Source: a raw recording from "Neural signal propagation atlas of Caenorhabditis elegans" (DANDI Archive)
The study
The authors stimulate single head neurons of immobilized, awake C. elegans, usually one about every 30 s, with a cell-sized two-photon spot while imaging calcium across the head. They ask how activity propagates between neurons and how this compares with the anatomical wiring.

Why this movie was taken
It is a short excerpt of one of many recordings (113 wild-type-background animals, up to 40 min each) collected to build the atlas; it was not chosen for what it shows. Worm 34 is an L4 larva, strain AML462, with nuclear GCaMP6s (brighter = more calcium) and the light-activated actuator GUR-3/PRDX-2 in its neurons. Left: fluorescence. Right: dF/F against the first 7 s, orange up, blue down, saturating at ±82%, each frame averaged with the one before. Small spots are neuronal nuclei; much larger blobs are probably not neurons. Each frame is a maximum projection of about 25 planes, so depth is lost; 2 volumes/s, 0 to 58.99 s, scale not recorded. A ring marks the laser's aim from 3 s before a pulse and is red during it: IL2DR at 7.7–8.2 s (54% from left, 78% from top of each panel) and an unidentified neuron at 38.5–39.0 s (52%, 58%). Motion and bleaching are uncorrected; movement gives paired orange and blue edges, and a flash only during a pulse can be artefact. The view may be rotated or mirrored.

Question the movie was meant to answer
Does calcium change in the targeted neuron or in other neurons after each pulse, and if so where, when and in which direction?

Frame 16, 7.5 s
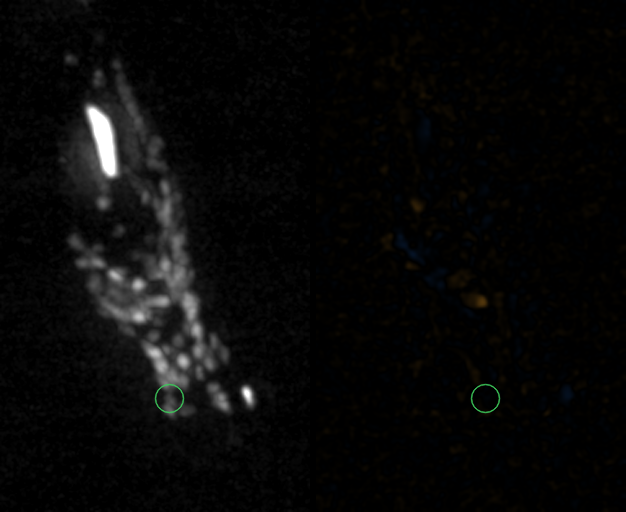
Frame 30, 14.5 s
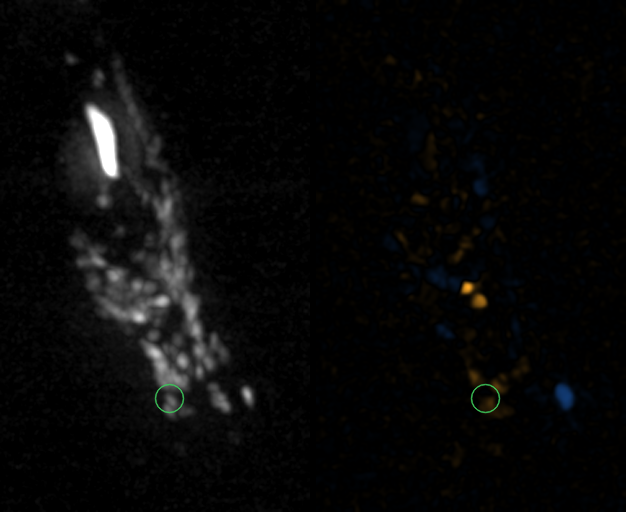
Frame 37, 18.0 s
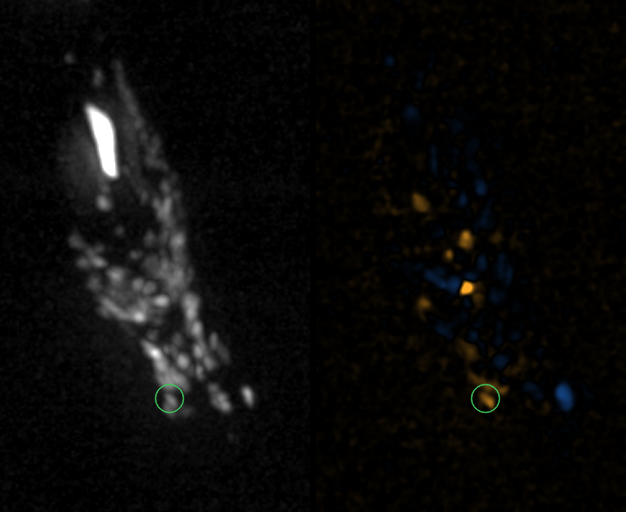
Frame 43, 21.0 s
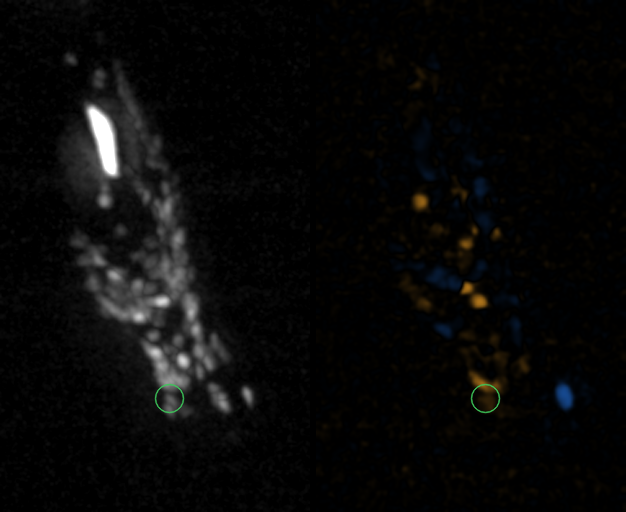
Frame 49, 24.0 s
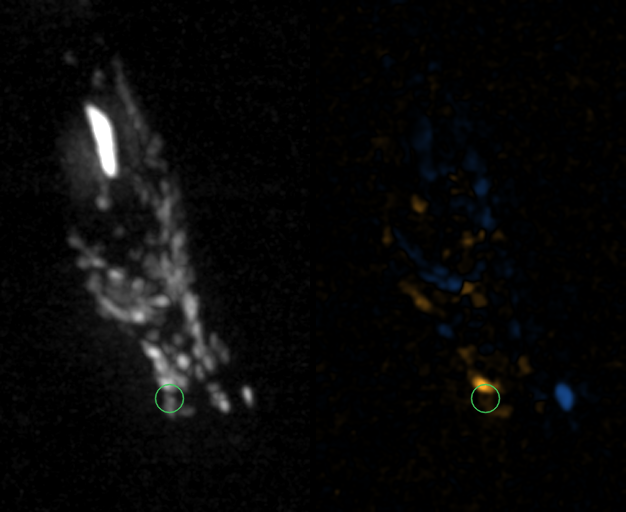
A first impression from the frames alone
One neuron has two active bouts with different companions: the early partner is absent from the second bout and a previously silent neighbour joins it. Seen: in the first bout (about 6-28 s) the target is accompanied by a touching partner on one side, which becomes the brighter of the two, and by nuclei toward the large body. In the second bout (from about 41 s) the early partner stays dark and a compact source on the other side of the target switches on from about 46-51 s. Known: graded synapses, gap junctions and peptides can make effective coupling depend on network state. Inference: the same neuron's rise is not tied to a fixed set of followers, so either the light-driven bout engages a different route or the early bout was common input arriving from upstream. With one bout of each kind, chance differences between spontaneous events remain possible.

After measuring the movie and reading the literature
One neuron, two active bouts, different neighbours join
In one worm, a head neuron became active twice in a minute, once alongside one nearby cell and once, after a laser pulse aimed at it, alongside another; with one bout of each kind and different triggers, this does not show that its connections changed, and the source study already reports such variation from trial to trial.

The test this claim needs, many bouts of the same neuron in 3D with identities, could not be run: the excerpt holds one bout of each kind in one worm.

What was seen is real. A mid-cluster nucleus brightens 1.46-fold between about 6 and 28 s, and 2.2-fold after its own pulse at 38.5 s, with its centre unchanged. A dim nucleus on one side, P, rises 2.65-fold in the first bout and stays flat in the second. A nucleus on another side, N, is flat in the first and rises 2.1- to 2.5-fold in the second. Both results survive changes of region size, omission of registration and the drawn ring. The two neighbours have separate, stable centres. N is not glow from the target: at equal target brightness it is 28 counts in the first bout and 38 in the second, though on five frames. The nucleus near the large body joins the first bout only; its later fall may be motion.

The cause is untested. The bouts have different triggers, so matching companions are not expected. The second starts at about 40 s, as a direct response could. The first coincides with a pulse aimed at IL2DR: IL2DR and P start together at 10.5 s, about 2.8 s after it, while the target seems to begin earlier, with a wide interval. P may therefore follow IL2DR's pulse, share its input, or be spontaneous. In the second bout N's onset is 41.25 or 43.25 s depending on the fit window, and the shorter-window interval overlaps the target's, so N could be a follower, a co-active cell, or a cell excited by the laser directly.

Several measurements weaken the reading. In the main movie and the three others with a nucleus risen twice, having no shared companion is what chance gives (probability 0.43-1.0), and only worm 40 had companions in both windows at the stricter threshold. A nucleus beside P dims as P rises. Its centre and width stay fixed and its fast fluctuations are unrelated to P's, against a motion exchange, but a slow roll in depth is possible.

Projection could hide a depth roll at P or place N beside the target when it lies at another depth. The right panel's two-frame averaging was avoided by measuring on the left panel. Excerpting hides earlier pulses and other bouts.

The source paper, read in passages, already says that downstream neurons respond to some stimulations and not others, and attributes this to state and history. PMC6894930 gives an identified example, AIA recruited by AWA in 56% of cases. What is left as new is one illustrative case.

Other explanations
1. Direct or off-target excitation of N by pulse 2, about 12%. For: N is about 10 raw px from T and its onset interval overlaps T's. Against: the paper reports a cell-sized spot and no response in most close neighbours. Untestable without depth.
2. Amplitude threshold, N joining only because T is stronger, about 10%. Against: N is up at matched T brightness, but only 5 frames in bout 2. Cannot explain P.
3. State-dependent routing of T's own output, about 6%. Needs repeated T bouts in the full recording; not run, not available here.
4. Motion or depth artefact for P, about 4%. For: A dims as P rises, box sum near-constant apart from 10,417 at 20-23 s. Against: A's centre (within 0.15 px) and width (3.85-4.02 px) are fixed, and fast A-P fluctuations are uncorrelated (r=-0.02 to 0.07). A slow axial roll remains possible.
5. Ring drawing or glow from T: rejected.
Remainder, about 3%: unknown.

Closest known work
PMC10632145 (opened, passages): same preparation and the same kind of variability; it uses repeated stimulation of identified pairs, whereas this is one unidentified cell, one bout of each kind.
PMC6894930 (opened, passages): AWA stimulation recruits AIA in only 56% of cases, delayed by more than 6 s on average; one identified pair with a mechanism and many trials.
Gordus et al. 2015: cited in PMC6894930 for AIB variability from network state; not found in search, not opened.
PMC8454901: search abstract only, not opened; theory of time-dependent functional connectivity.
Left as new: only the single example.

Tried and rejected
- One nucleus shifting around T: rejected.
- Ring overlay (19% of P and 12% of N pixels touched): removed; result unchanged with or without it.
- Glow from T: rejected.
- Global brightness or bleaching: local median 14.3-15.4 counts throughout.
- Saturation: T in 0.5% of samples, P and N none.
- Lateral motion or fast A-P exchange: not supported.
- My first claims, withdrawn: that IL2DR rises after P (a fit gives the same onset, 10.5 s); that N clearly lags T by 3 s (window-dependent); that non-repeating companions elsewhere are evidence (expected by chance).
- Not run: full 3D traces, cell identities, pulse history before the clip.

